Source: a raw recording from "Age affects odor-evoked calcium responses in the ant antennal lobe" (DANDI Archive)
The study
The authors image calcium in the antennal lobe of living clonal raider ants (Ooceraea biroi) to ask whether odour coding differs between young, nurse-like ants (about two weeks old) and older, forager-like ants (about two months old). Ants receive five general odorants, two alarm pheromones or paraffin oil solvent, with odours at 3% or 48%.

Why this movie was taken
It is one trial of that collection, not chosen for what it shows. A 15-day-old worker is given 3% 4-methyl-3-heptanol (alarm pheromone), triggered from 2.4 to 7.4 s. GCaMP6s in Orco-positive olfactory sensory neurons reports calcium in their axons in the glomeruli. Right antennal lobe; up is lateral, right anterior, though the picture may be rotated or mirrored. Two-photon, 40 volumes 1.21 s apart, 0 to 47.18 s; 0.385 µm pixels. Top row: mean of 4 planes 25-70 µm deep; bottom: mean of 4 planes 85-130 µm deep. Left: fluorescence, contrast set per row. Right: dF/F against the first 3 volumes (dark grey no change, brighter a rise, black a fall). Only 8 of 33 planes are used, so some glomeruli are missed. Planes are aligned in x and y only; depth shifts can cause flicker or mottling, and bleaching slow dimming.

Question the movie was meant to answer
Does calcium in the glomeruli change around the odour, and if so where, when and for how long?

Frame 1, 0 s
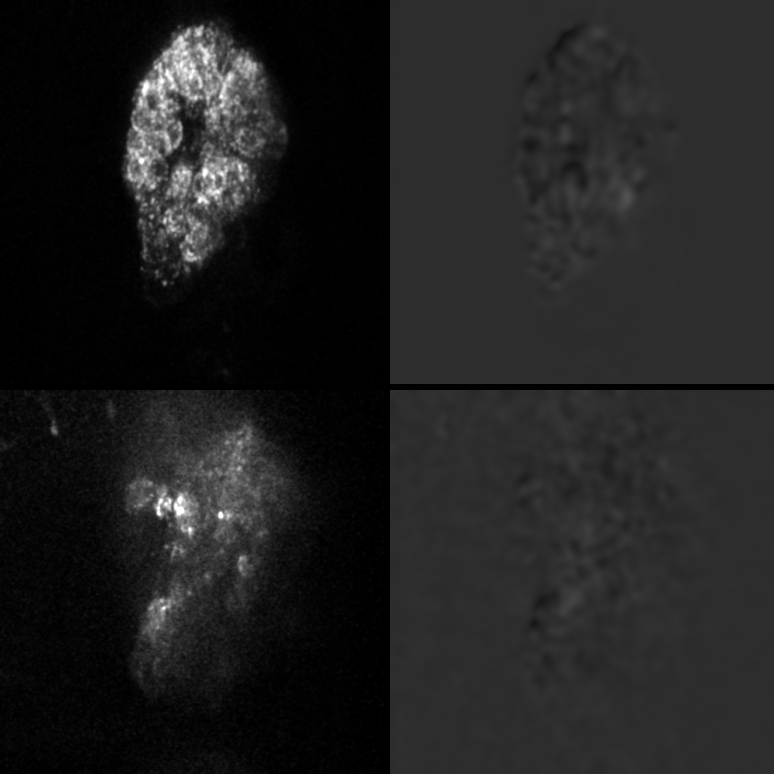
The antennal lobe is the ant's first odour-processing centre. Each olfactory sensory neuron in the antenna typically expresses one odorant receptor together with the co-receptor Orco. Neurons sharing a receptor send their axons to the same glomerulus, where they synapse onto projection neurons and local interneurons. Clonal raider ants have about 500 glomeruli. When an odorant opens the receptor-Orco channels, spikes reach the axon terminals, calcium enters through voltage-gated channels, and GCaMP6s brightens, so this signal reports the lobe's input rather than its output. The trial asks which glomeruli respond to 4-methyl-3-heptanol, which earlier work in this species found to activate only a few.

The lobe is now at rest, 2.4 s before odour is triggered. Resting GCaMP6s outlines packed, rounded glomeruli in the shallow planes, surrounding a dark core that probably holds neurites lacking the indicator. The deeper lobe is dimmer, partly through light scattering, with a few bright terminals whose brightness could reflect more indicator or higher resting calcium. dF/F shows only weak mottling and one faintly raised patch in the shallow planes, within what small depth shifts could produce. This volume also belongs to the baseline, so dF/F should be near zero, and no glomerulus shows a clear calcium event.

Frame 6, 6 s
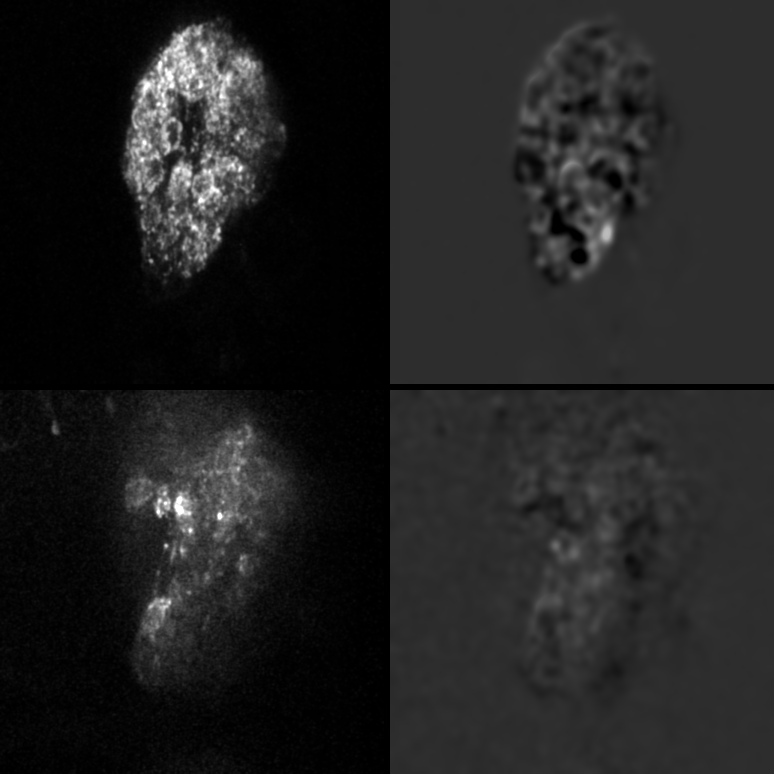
The brain has probably shifted in depth during the odour, and no glomerulus yet shows a convincing calcium response. The change is abrupt: dF/F stays nearly flat through 2 s and weakly uneven at 4 and 5 s. By 6 s, about 3.6 s after the trigger, rises and falls lie side by side across the whole shallow lobe. Resting GCaMP6s agrees, because glomerular outlines near the core and the tapered end have changed shape, and in the deep planes beaded, probably axonal, processes have become clearer. Odour-driven calcium entry should instead brighten whole glomeruli with their outlines unchanged.

The brightest patch, on the margin near the tapered end, sits beside strong falls. That margin brightened faintly at 4 s and partly darkened at 5 s, unlike a steadily building response, though a small real signal could be hidden. Alarm pheromone makes these ants agitated in behavioural work, so the ant itself may have moved, but spontaneous movement is equally possible.

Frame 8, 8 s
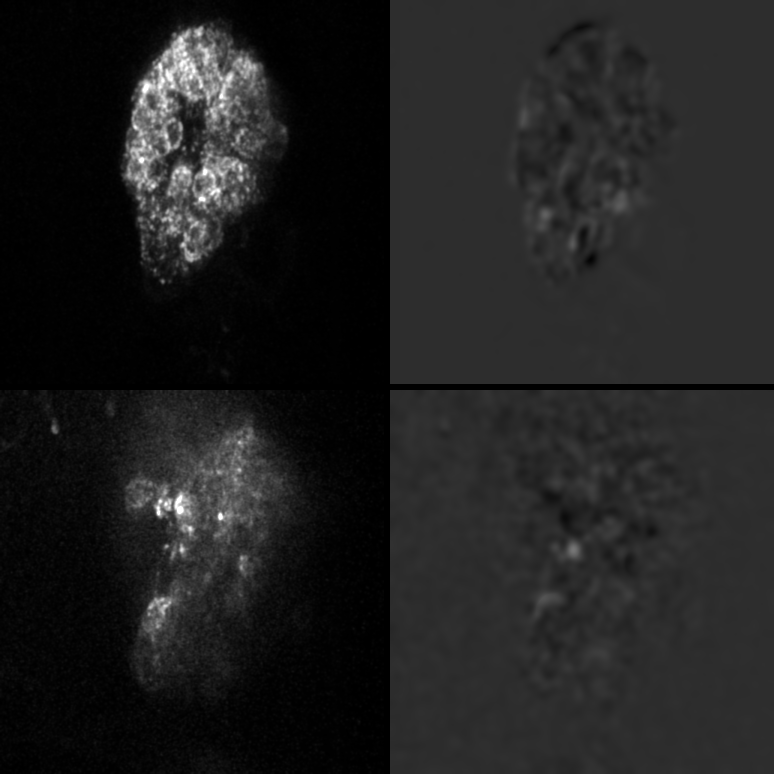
The brain has probably moved most of the way back to its starting depth, which supports reading the 6 s pattern as displacement rather than calcium. The mottled pattern holds almost unchanged at 7 s. By 8 s, about 1 s after the odour command ended, rises and falls collapse together across the shallow lobe, and ring-shaped glomeruli reappear at the tapered end. Decaying calcium would not erase the falls in step with the rises. The bright margin patch has gone too, so it was probably not an odour response.

Of the weak rises that remain, the most persistent lies in the deep planes, among the beaded, probably axonal, processes. It was ring-like at 6 and 7 s and is now a compact spot. Sensory axons there could hold raised calcium, but falls lie nearby and the return may be incomplete, so it is only a candidate.

The displacement filled only the last part of the odour window. The lobe also shifted 2-4 s after the trigger in two other trials on this ant, one with the same pheromone and one with 3-hexanone. The ant may therefore be moving in response to stimulation, whether odour or airflow, rather than to the pheromone in particular.

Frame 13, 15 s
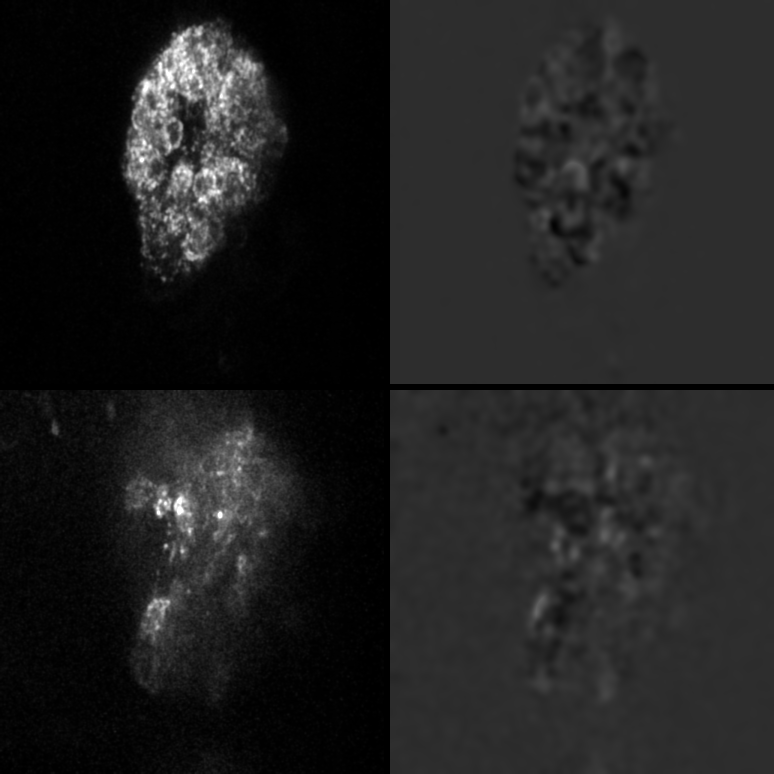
One deep glomerulus is probably responding to the odour. At the far corner of the tapered end, a dim patch about 8 by 17 µm fills smoothly from 10 s. Its GCaMP6s stands about 35-40% above rest from 10 to 15 s, whereas the tissue around it gains about 6%. No strong fall adjoins it, and the shallow lobe is at its quietest at 10 s, so a changed section explains it poorly. The same place brightened more strongly in another trial of this pheromone on this ant, and similar places did so in two other ants. It also rose with 3-hexanone, so these neurons may be broadly tuned. A start 6-7 s after the trigger suggests slow odour arrival, since the hexanone response itself began only at about 7 s. The signal is faint, so my confidence is moderate.

The rest of the lobe is probably drifting slowly in depth. Shallow falls and weaker rises build through 15 s, and the rise near the core traces a glomerular rim. The deep candidate spot weakens by 12 s and gives way to small patches among the beaded processes. A deep glomerulus toward the tapered end keeps a crescent-shaped rise that hugs one edge beside falls, so displacement explains that better than calcium entry.

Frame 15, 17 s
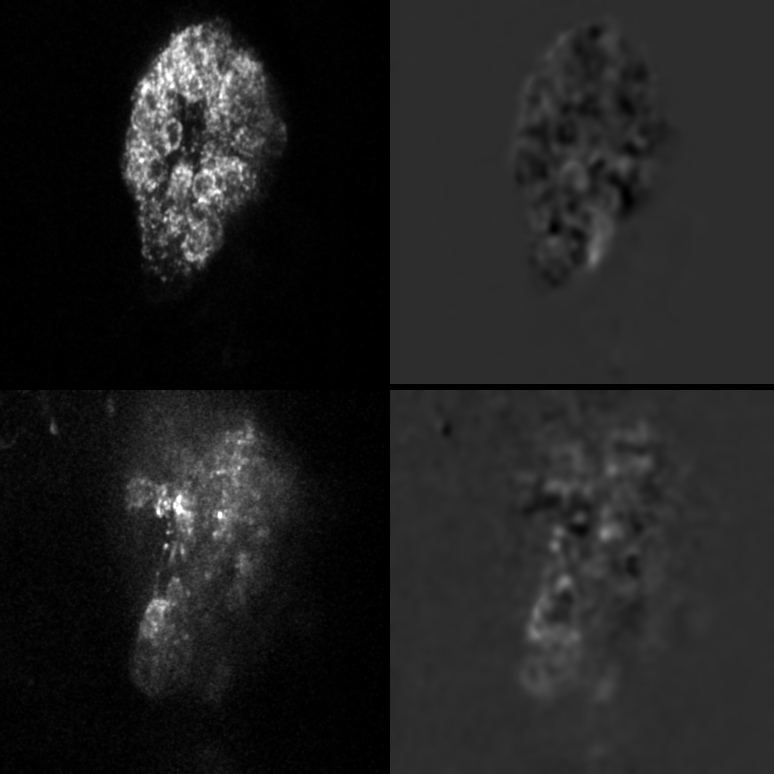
The brain has probably been displaced again, about 10 s after the odour command ended, and the broad deep changes fit that better than a new calcium response. At 16 s a thin fall lines part of the shallow lobe's margin, as a small residual sideways shift would produce. By 17 s that fall has gone, falls dot the shallow lobe and a bright streak appears on its margin near the tapered end. A streak near that margin also accompanied the 6 s displacement, suggesting a tissue edge that is sensitive to movement rather than a responding glomerulus.

In the deep planes, the crescent lengthens at 16 s, then gives way to a broken ring around a dark centre. Resting GCaMP6s shows the neighbouring outlines changing too, as a different section would. The broader rise beyond it, toward the tapered end, fills tissue more evenly and could include real calcium entry, but the same area was slightly darkened one volume earlier, and the deep lobe as a whole brightens by about 6%, as it did less strongly at 6 s.

The probable responding glomerulus at the far corner drops to about 9% above rest at 16 s and stands about 60% above it at 17 s. Sensory calcium is unlikely to swing so far between volumes, so movement is distorting a response that probably continues.

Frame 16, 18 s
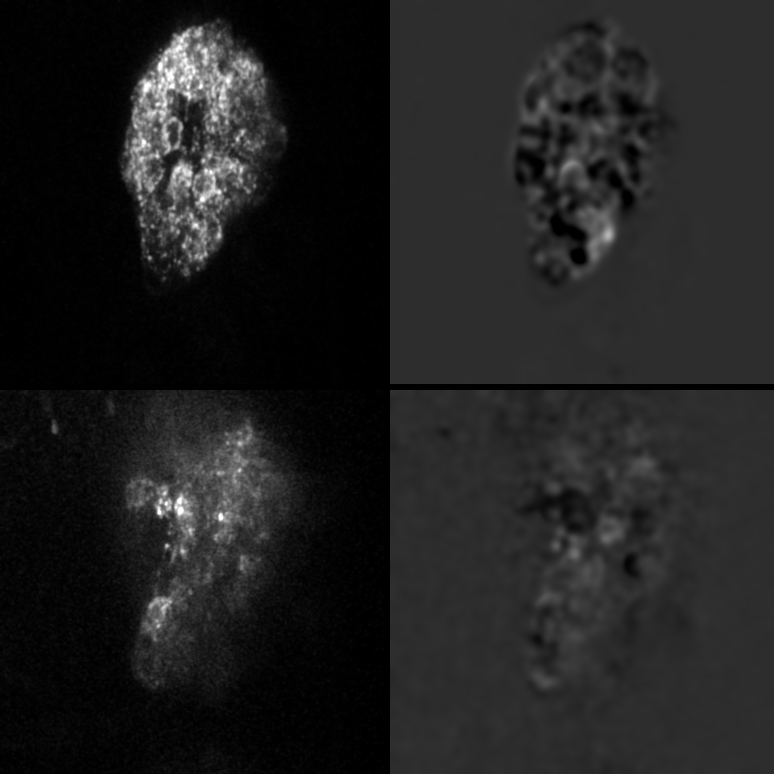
The brain has probably been displaced much as it was at 6-7 s, and the broad deep rise that could have been calcium entry did not last. The shallow glomeruli now look more like those at 6-7 s than like those at rest, as if the lobe were moving to nearly the same place again. One volume later, the broad rise toward the tapered end is mostly gone, leaving small falls and a faint rim. Calcium can decay after a brief event, but falling below baseline in patches while the broken ring beside it breaks up fits a new section better. Resting GCaMP6s agrees: this end has dimmed from filled tissue to a thin outline.

The probable responding glomerulus at the far corner is almost back to its resting signal. It fell below rest in the 6-7 s displacement too, so this section probably misses part of it.

In the shallow lobe, falls deepen and trace glomerular rims, while the marginal streak widens into a patch about the size of a glomerulus. That shape alone could suggest active terminals, but very strong falls adjoin it and the ring-shaped glomerulus there has lost its clear outline, so displacement remains likelier. Among the deep processes, a small patch near the core persists from 17 s but turns ring-like, which is also weak evidence for calcium.

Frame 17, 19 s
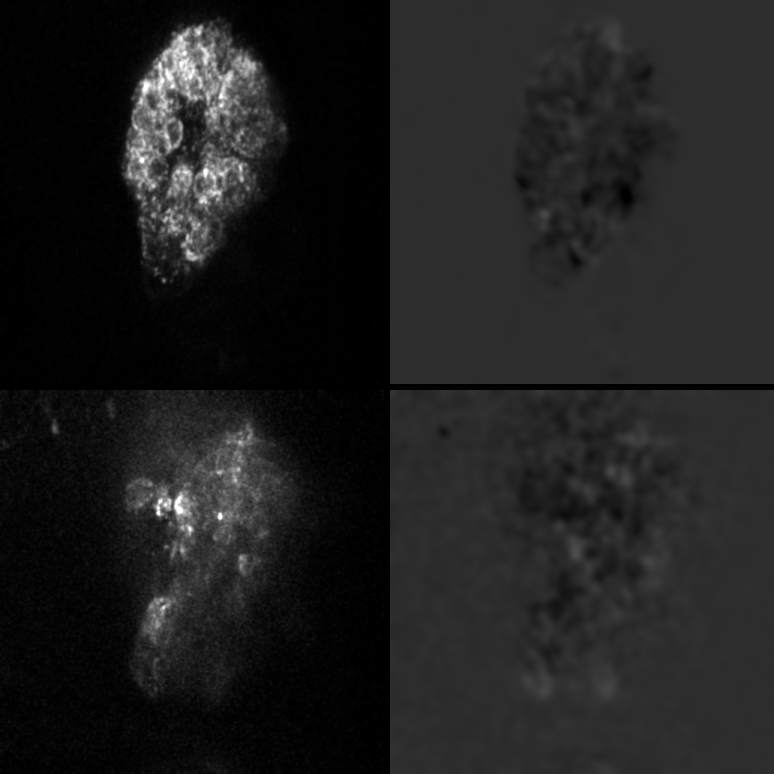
The brain has probably returned most of the way to its starting depth, and the probable responding glomerulus at the deep tapered end is bright again. Two faint rises sit at that end. The one at the far corner is the place that filled from 10 s. With the lobe now close to its starting section, its GCaMP6s stands almost 50% above rest, against about 9% in the tissue around it. Sensory terminals there probably still hold raised calcium about 12 s after the odour command ended. The other rise, along the outer rim, sits where resting outlines have changed and is less convincing.

In one volume the shallow marginal patch disappears while most of the strong falls beside it shrink, and glomerular outlines near the core and tapered end sharpen. Decaying calcium could dim the patch but would not restore the falls at the same time, so the glomerulus-sized rise at 18 s was probably displaced tissue.

What remains is a weak, widespread fall of about 5% at both depths. It appeared within one volume, too suddenly for bleaching, so a small leftover depth offset fits better; a lobe-wide drop in resting axonal calcium cannot be excluded. One strong fall on the shallow margin persists from 18 s, suggesting an incomplete return.

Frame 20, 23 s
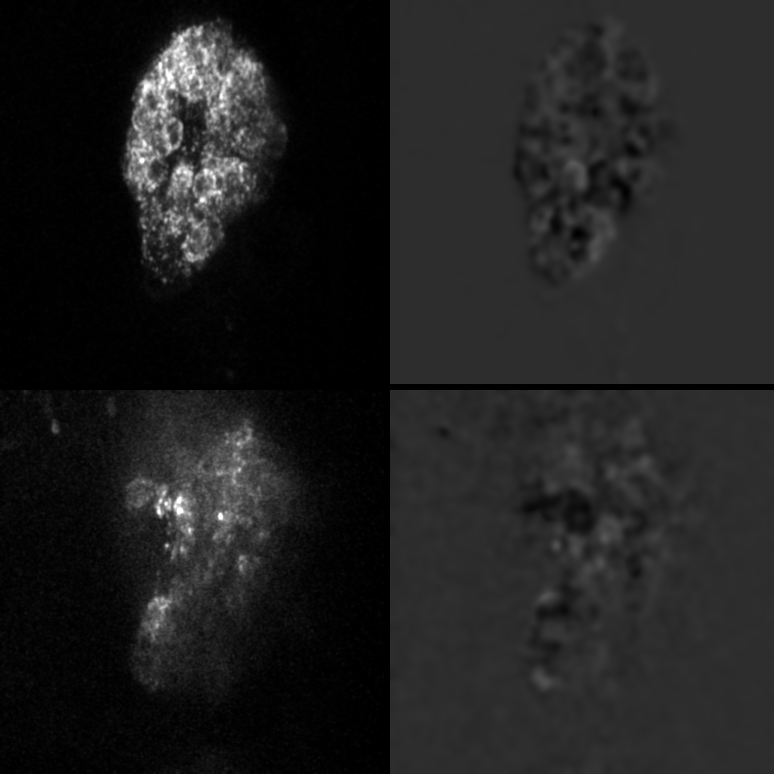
The brain is probably moving back and forth between nearby depths, while the probable response at the deep tapered end fades. The far-corner glomerulus flickers between about 10 and 35% above rest, weaker on average than at 10-19 s, as odour-evoked calcium would decay. No other glomerulus shows a convincing late response.

The rise beside the core reappears at 21 s, nearly vanishes at 22 s and returns at 23 s, while the marginal streak near the tapered end does the reverse, peaking at 22 s beside a strong fall. Two tissue edges trading places from one volume to the next fit repeated small displacements better than terminals filling with calcium and clearing it. The widespread shallow fall at 19 s eases by 21 s before patchy falls return, as a changing depth offset would produce.

In the deep planes, the fall over the bright terminals near the core is clearer at 22-23 s than at 21 s, and reaches about 7-8% below rest. It has been growing slowly since the odour window. Lower calcium in those axons, for example through presynaptic inhibition, is possible, but bright tissue slipping gradually out of the section, with some bleaching, is likelier.

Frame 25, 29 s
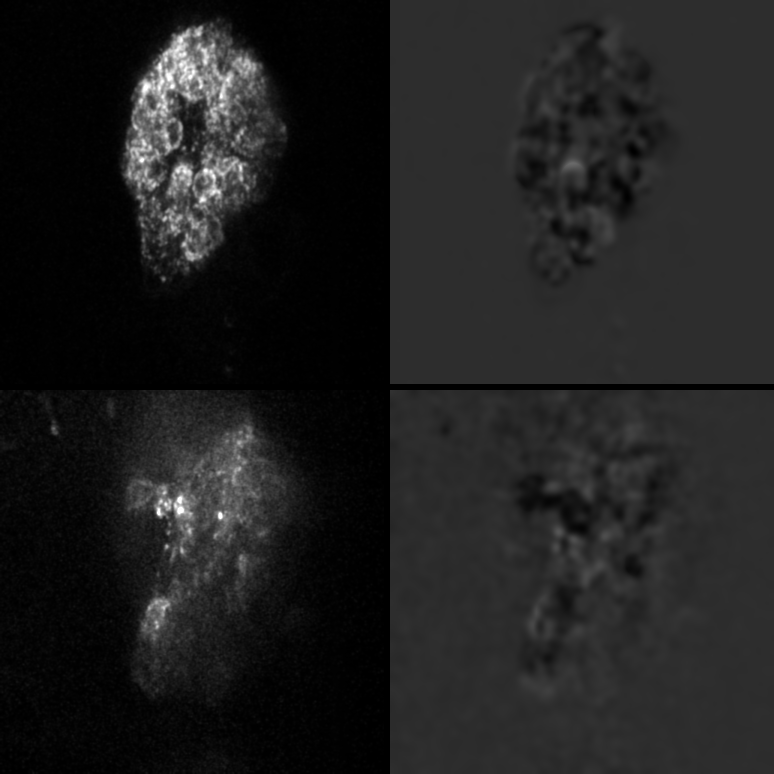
The brain has probably settled near a new depth and still wobbles around it, and the probable deep response is ending about 22 s after the odour command ended. The far-corner glomerulus keeps flickering, but by 27-29 s it averages little above its resting signal. The shallow rise beside the core, which came and went before, now stays through the interval. It ends as a thin cap on one edge of its glomerulus, as a lasting shift in section would produce, whereas active terminals should brighten more of the glomerulus.

In the deep planes, the fall over the bright terminals near the core also lasts, and by 28-29 s it is stronger toward the neighbouring round glomerulus, which looks fainter. The whole lobe is now about 3-5% dimmer than at the start. A sustained depth offset fits the stronger local fall best, though bleaching or lower resting calcium could contribute.

Along the outer rim of the tapered end, a small rise fades at 25 s, returns at 27 s and is nearly gone by 28 s. A thin rim then outlines part of the glomerulus there at 29 s, more like moving edges than calcium entry.

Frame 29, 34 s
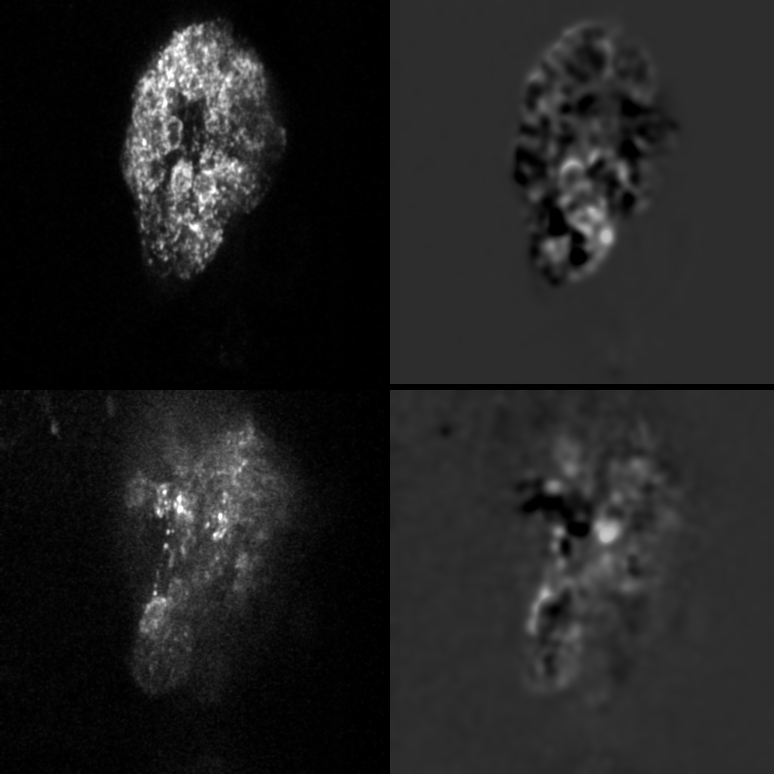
The brain has probably been displaced again, about 26 s after the odour command ended, and a new calcium response remains unconvincing. The lobe holds nearly steady through 31 s. At 33 s a rise appears on the shallow margin near the tapered end, where movement produced streaks before, while the deep planes barely change. By 34 s strong rises and falls interlock at both depths, the ring-shaped glomerulus beside the core loses its clear outline, and the deep tapered end fills in. The shallow section again resembles that at 6-7 and 18 s but departs further from rest, so this looks like the same movement repeated more strongly.

The strongest deep rise is a compact spot beside the bright terminals, where a cluster of puncta now surrounds what was a single bright point. Synchronous calcium entry into those axons could do this, but it was only faint at 31 s and weaker at 33 s, and it jumps together with the whole lobe. The same place brightened more weakly in the earlier displacements at 7 and 17-18 s, so newly sectioned terminals are likelier.

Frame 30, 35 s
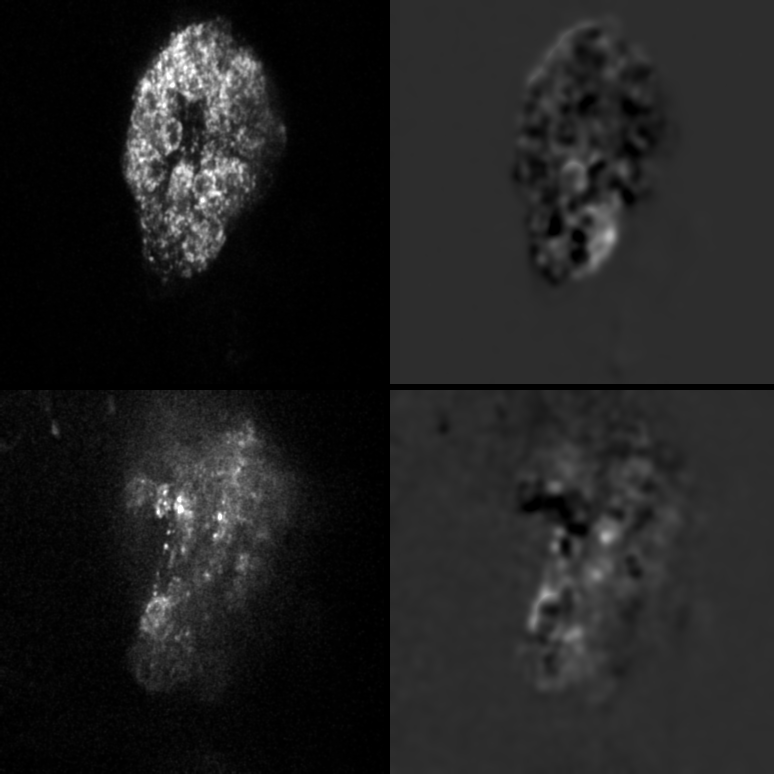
The brain has probably moved part of the way back, and the deep spot has weakened with the rest of the pattern, as expected if newly sectioned terminals produced it. In one volume the spot loses about a quarter of its rise and its cluster of puncta thins to a few points, while shallow rises and many falls shrink and the ring-shaped glomerulus beside the core regains its outline. GCaMP6s could also dim this quickly after a brief calcium event, but that would not restore the shallow falls or glomerular outlines.

The return is incomplete. On the shallow margin near the tapered end, the compact rise weakens but spreads into a broad crescent. Its more even filling could include calcium entry, yet strong falls still adjoin it, resting outlines there have changed, and this margin has followed earlier movements. A thin rise along the margin at the lobe's opposite end also suggests a leftover shift or tilt.

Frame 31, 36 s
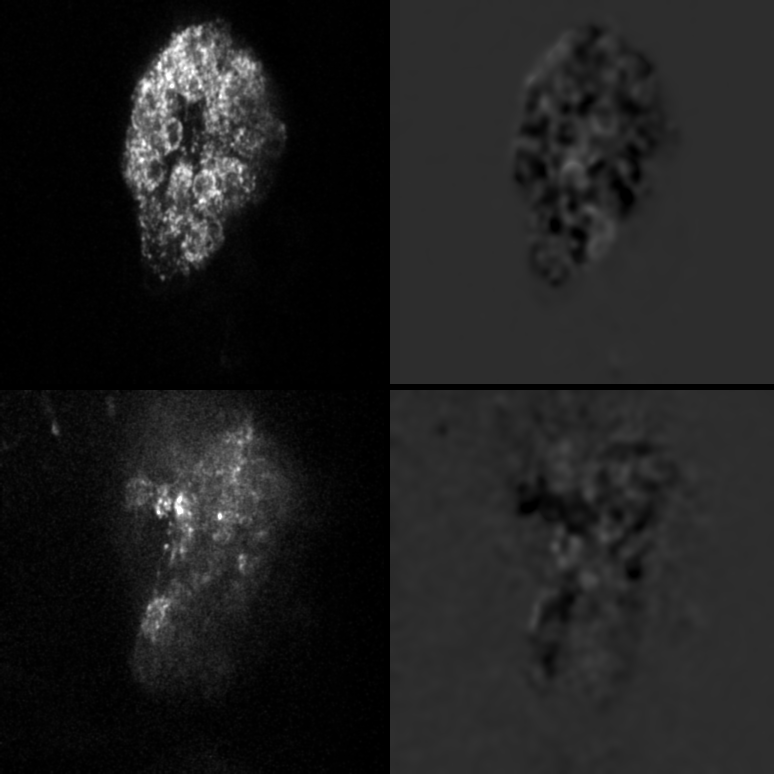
The brain has probably moved back toward the offset depth it held before 33 s, and the marginal crescent that might have included calcium entry has not lasted. Within one volume the crescent shrinks to a faint, ring-like trace, and the thin rise along the opposite margin nearly vanishes. GCaMP6s could dim this fast after brief activity, but rises at both ends and both depths fade together, and the resting outlines at the tapered end change again, so a shared displacement fits better.

In the deep planes, the compact spot beside the bright terminals is nearly gone, and the rise edging the glomerulus toward the tapered end thins to a sliver. The blackest part of the fall near the bright terminals eases in the same volume, so that part followed the movement. The terminals as a whole do not recover: they stay about 12% below rest, and the lobe at both depths about 6% below. A depth offset and bleaching probably both contribute. Scattered shallow falls remain, so the lobe is still not at its baseline section.

